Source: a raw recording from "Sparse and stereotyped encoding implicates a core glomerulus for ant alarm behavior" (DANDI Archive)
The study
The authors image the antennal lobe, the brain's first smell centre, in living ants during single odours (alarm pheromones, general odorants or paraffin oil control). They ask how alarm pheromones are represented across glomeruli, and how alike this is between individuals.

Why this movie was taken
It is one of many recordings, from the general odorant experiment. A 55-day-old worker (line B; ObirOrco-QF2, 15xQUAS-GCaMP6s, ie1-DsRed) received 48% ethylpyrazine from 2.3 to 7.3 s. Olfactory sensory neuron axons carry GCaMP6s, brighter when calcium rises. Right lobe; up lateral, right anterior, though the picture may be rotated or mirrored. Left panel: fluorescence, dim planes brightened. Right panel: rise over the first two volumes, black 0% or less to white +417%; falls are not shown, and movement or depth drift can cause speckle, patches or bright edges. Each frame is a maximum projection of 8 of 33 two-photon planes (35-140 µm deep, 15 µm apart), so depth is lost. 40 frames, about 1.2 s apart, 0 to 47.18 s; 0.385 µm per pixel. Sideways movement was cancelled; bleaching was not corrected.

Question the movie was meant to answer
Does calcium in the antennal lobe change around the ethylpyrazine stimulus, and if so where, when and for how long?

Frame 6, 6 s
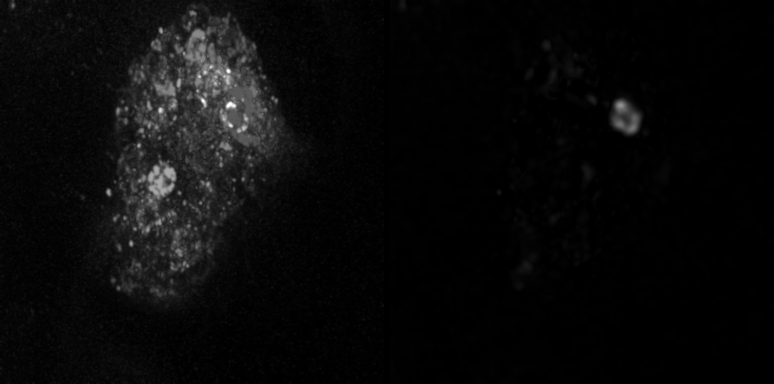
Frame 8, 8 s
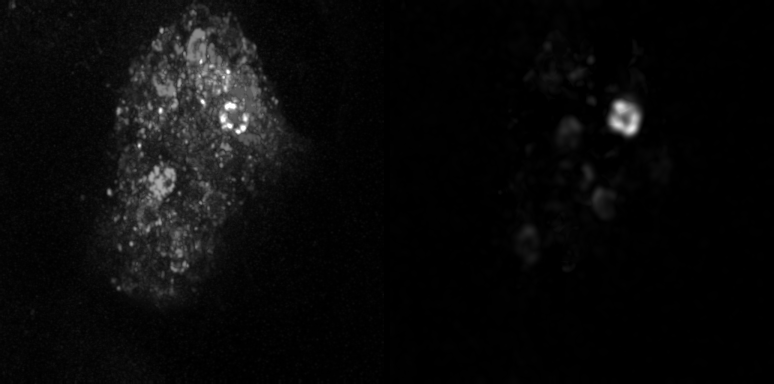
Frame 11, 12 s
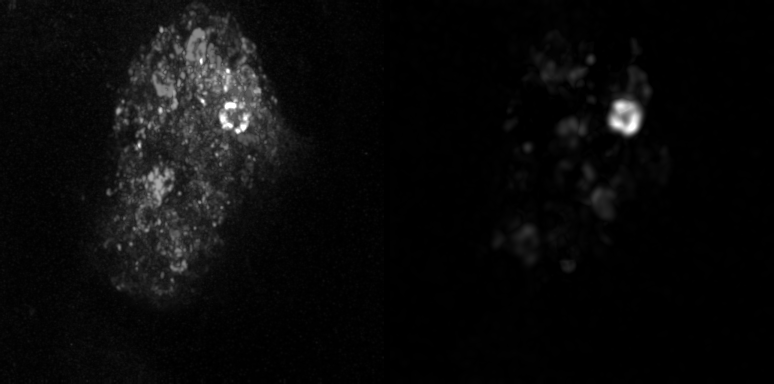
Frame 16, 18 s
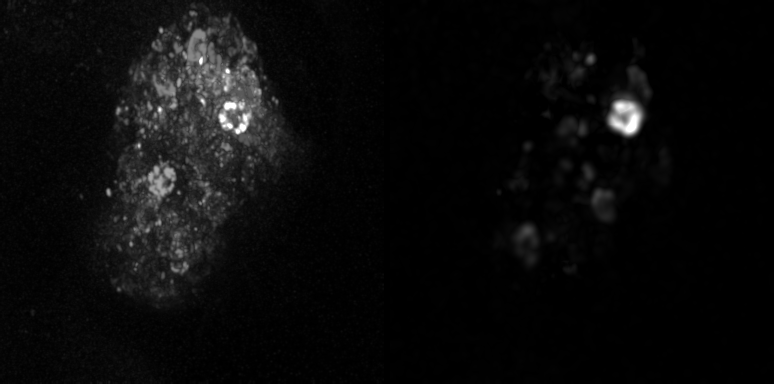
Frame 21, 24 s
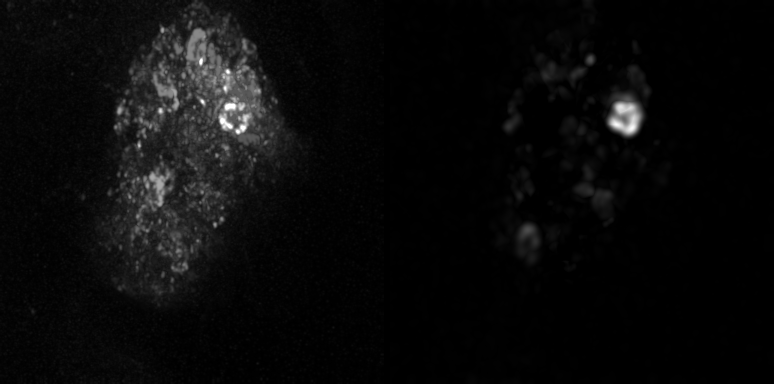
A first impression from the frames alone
Sensory input to one glomerulus stays high for almost 40 s after a 5 s odor pulse. Seen: the ring appears at 5 s, keeps rising after the valve closes at 7.3 s, levels off by about 11 s and is still closed and strong at 47 s. It ends only about a quarter below its plateau in a similar view. Known: GCaMP6s typically decays over a second or two, so sensor lag alone fits poorly. Inference: the receptor neurons probably keep firing to retained ethylpyrazine with little net adaptation. Slow calcium clearance, or a receptor that stays open after brief odor contact, are alternatives. An input that works more like an integrator than a pulse detector would change how downstream neurons could read odor timing.

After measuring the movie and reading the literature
One smell glomerulus stays active 40 seconds after odour
After a 5-second puff of ethylpyrazine, the sensory endings in one spot of an ant's smell centre kept about 70% of their calcium signal for 40 seconds; in the same ant another odour faded faster in what looks like the same spot, but lingering odour has not been ruled out.

What is missing comes first: nobody recorded firing or odour at the antenna in these movies, so the cause is untested. What is seen is calcium in sensory endings.

The glomerulus does stay bright. It begins to rise at 4.8 s, is half way up when the valve closes at 7.3 s, levels off near 11 s and is still strong at 47 s. In pixels that never clip, the late level is 0.69 of plateau, a fall nearer a third than a quarter, some of which may be bleaching or drift.

In 4 of 4 ethylpyrazine movies, from three ants, the strongest site kept at least 0.69. Only two, both from one ant, are clean; movement or a changing view spoils the others. Nor is persistence general: 9 of 23 ethylpyrazine sites kept 0.6 or more, against 0 of 10 with 3-hexanone in the same ant.

The useful control is one ant, one trial per odour. Its 3-hexanone movie registers with its second ethylpyrazine trial at zero shift, with matching response shapes. At 36-47 s the shared spot kept 0.65 of its ethylpyrazine response and 0.26 of its 3-hexanone response; intervals do not overlap, though they do at 29-35 s. Matched for response size (80-120%), the values are 0.54 and 0.22, against 0.04 elsewhere in the lobe with 3-hexanone. Thus odour matters, so sensor lag or a fixed slow clearance is not enough; but the glomerulus matters too.

Could processing make this? Projection over 8 of 33 planes and taking the largest dF/F could merge two neighbouring glomeruli, and could hide a small depth shift; it could therefore blur the odour comparison. It is unlikely to create a ring that starts with the odour, appears in the fluorescence panel and recurs in a second trial. The clip is the whole recording, so when the signal ends is unknown.

My best explanation is that ethylpyrazine goes on acting, somewhere between tubing and receptor (about 60%). One prediction failed: if odour faded slowly, the strongest sites should outlast the weak ones, and amplitude did not predict persistence (rho 0.40 and 0.01, neither significant). Lasting terminal calcium without firing is a serious rival (about 30%); fly terminals recruit calcium stores after 5 s odours. 'Integrator' is not supported, since pulse length was never varied.

The source paper could not be opened. The follow-up shows time courses only for six alarm-related glomeruli, none driven by ethylpyrazine. The nearest precedent is mosquito CO2 neurons firing for five minutes after 3 s of an odour. What remains new is a possible ant case, in calcium only, clean in one ant. An odour detector with single-sensillum recording would decide it.

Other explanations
1. Odour delivery outlasts the valve (tubing, vial, parafilm or antenna surface; 48% is a very high dose): about 35%. For: rise continues after closure; no detector trace in the methods passages read. Against: constant filtered air, 600 mL/min (follow-up paper); five of eight sites in the main movie fall to 0.35 or less while odour would still be present, though a less sensitive receptor could do that.
2. Odour retained in the sensillum, or a receptor that stays active after brief contact: about 25%. For: odour specificity; ultra-prolonged firing in mosquito CO2 neurons. Against: no spike recording; amplitude does not predict persistence.
3. Terminal calcium stays high without firing (stores, slow extrusion, sensor buffering): about 30%, alone or added. For: same glomerulus is slow with 3-hexanone too (0.26 against 0.04 or less elsewhere late, checks, with a few 3-hexanone sites up to 0.32); fly terminals recruit calcium stores after 5 s odours. Against: odour difference at matched response size.
4. Projection, scaling, drift or damage: about 5%. See the report.
5. True temporal integration: about 5%; pulse length never varied.

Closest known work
Nearest: PMC6385339 (opened in passages). A 3 s exposure to (E)-2-methylbut-2-enal leaves mosquito CO2 neurons firing about 50 spikes/s for at least 5 min. Same: odour-specific activity far outlasting a short pulse. Differs: Gr receptor, mosquito, spikes. Left as new: an ant, Orco-driver-labelled terminals, ethylpyrazine, in calcium only.
PMC11265976 (opened): same lab, animal, sensor; slower decline to 3-hexanone in PGb of old ants. Differs: other odour and, by its account, glomeruli not activated by ethylpyrazine.
PMC5960692 (opened in passages): fly receptor axons show odour-specific prolonged calcium, odour pulses checked by detector. Differs: in most glomeruli positive responses reach baseline within the 20 s recording.
PMC3226658 (opened in passages): 5 s odour recruits store calcium in fly receptor terminals; mechanism for rival 3.
PMC6581506 (opened in passages; abstract): fly terminal calcium sustained on long timescales, unlike firing at the antenna.
PMC3499765 (opened in passages): fly receptor types differ in adaptation to pulses up to 2 s.
PMC3414785 (abstract only): an odorant-degrading esterase affects response dynamics.
From memory, not tested: 'supersustained' fly responses (Montague 2011), ultra-prolonged CO2 neurons (Turner 2011); searches did not return them.

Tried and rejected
Clipping as cause of the plateau: unclipped pixels give the same ratio. Drift: explains dips, not persistence. Slow sensor or preparation as sole cause: three 3-hexanone glomeruli in the same ant fall to half by about 17 s. Larger response as sole cause: fails amplitude matching. My own idea that only the most sensitive sites persist: not supported, dropped. rec_16004310 as evidence of integration: its top site changes shape as the view shifts, and its 241 and 255% sites fell to about half. rec_15998733: too much movement. A check's 3-hexanone comparison was void because its focus gate removed every early frame; redone with medians in a check. Main movie against rec_15991605 registers weakly (0.33), so identity of the glomerulus between those two rests on position and shape only.

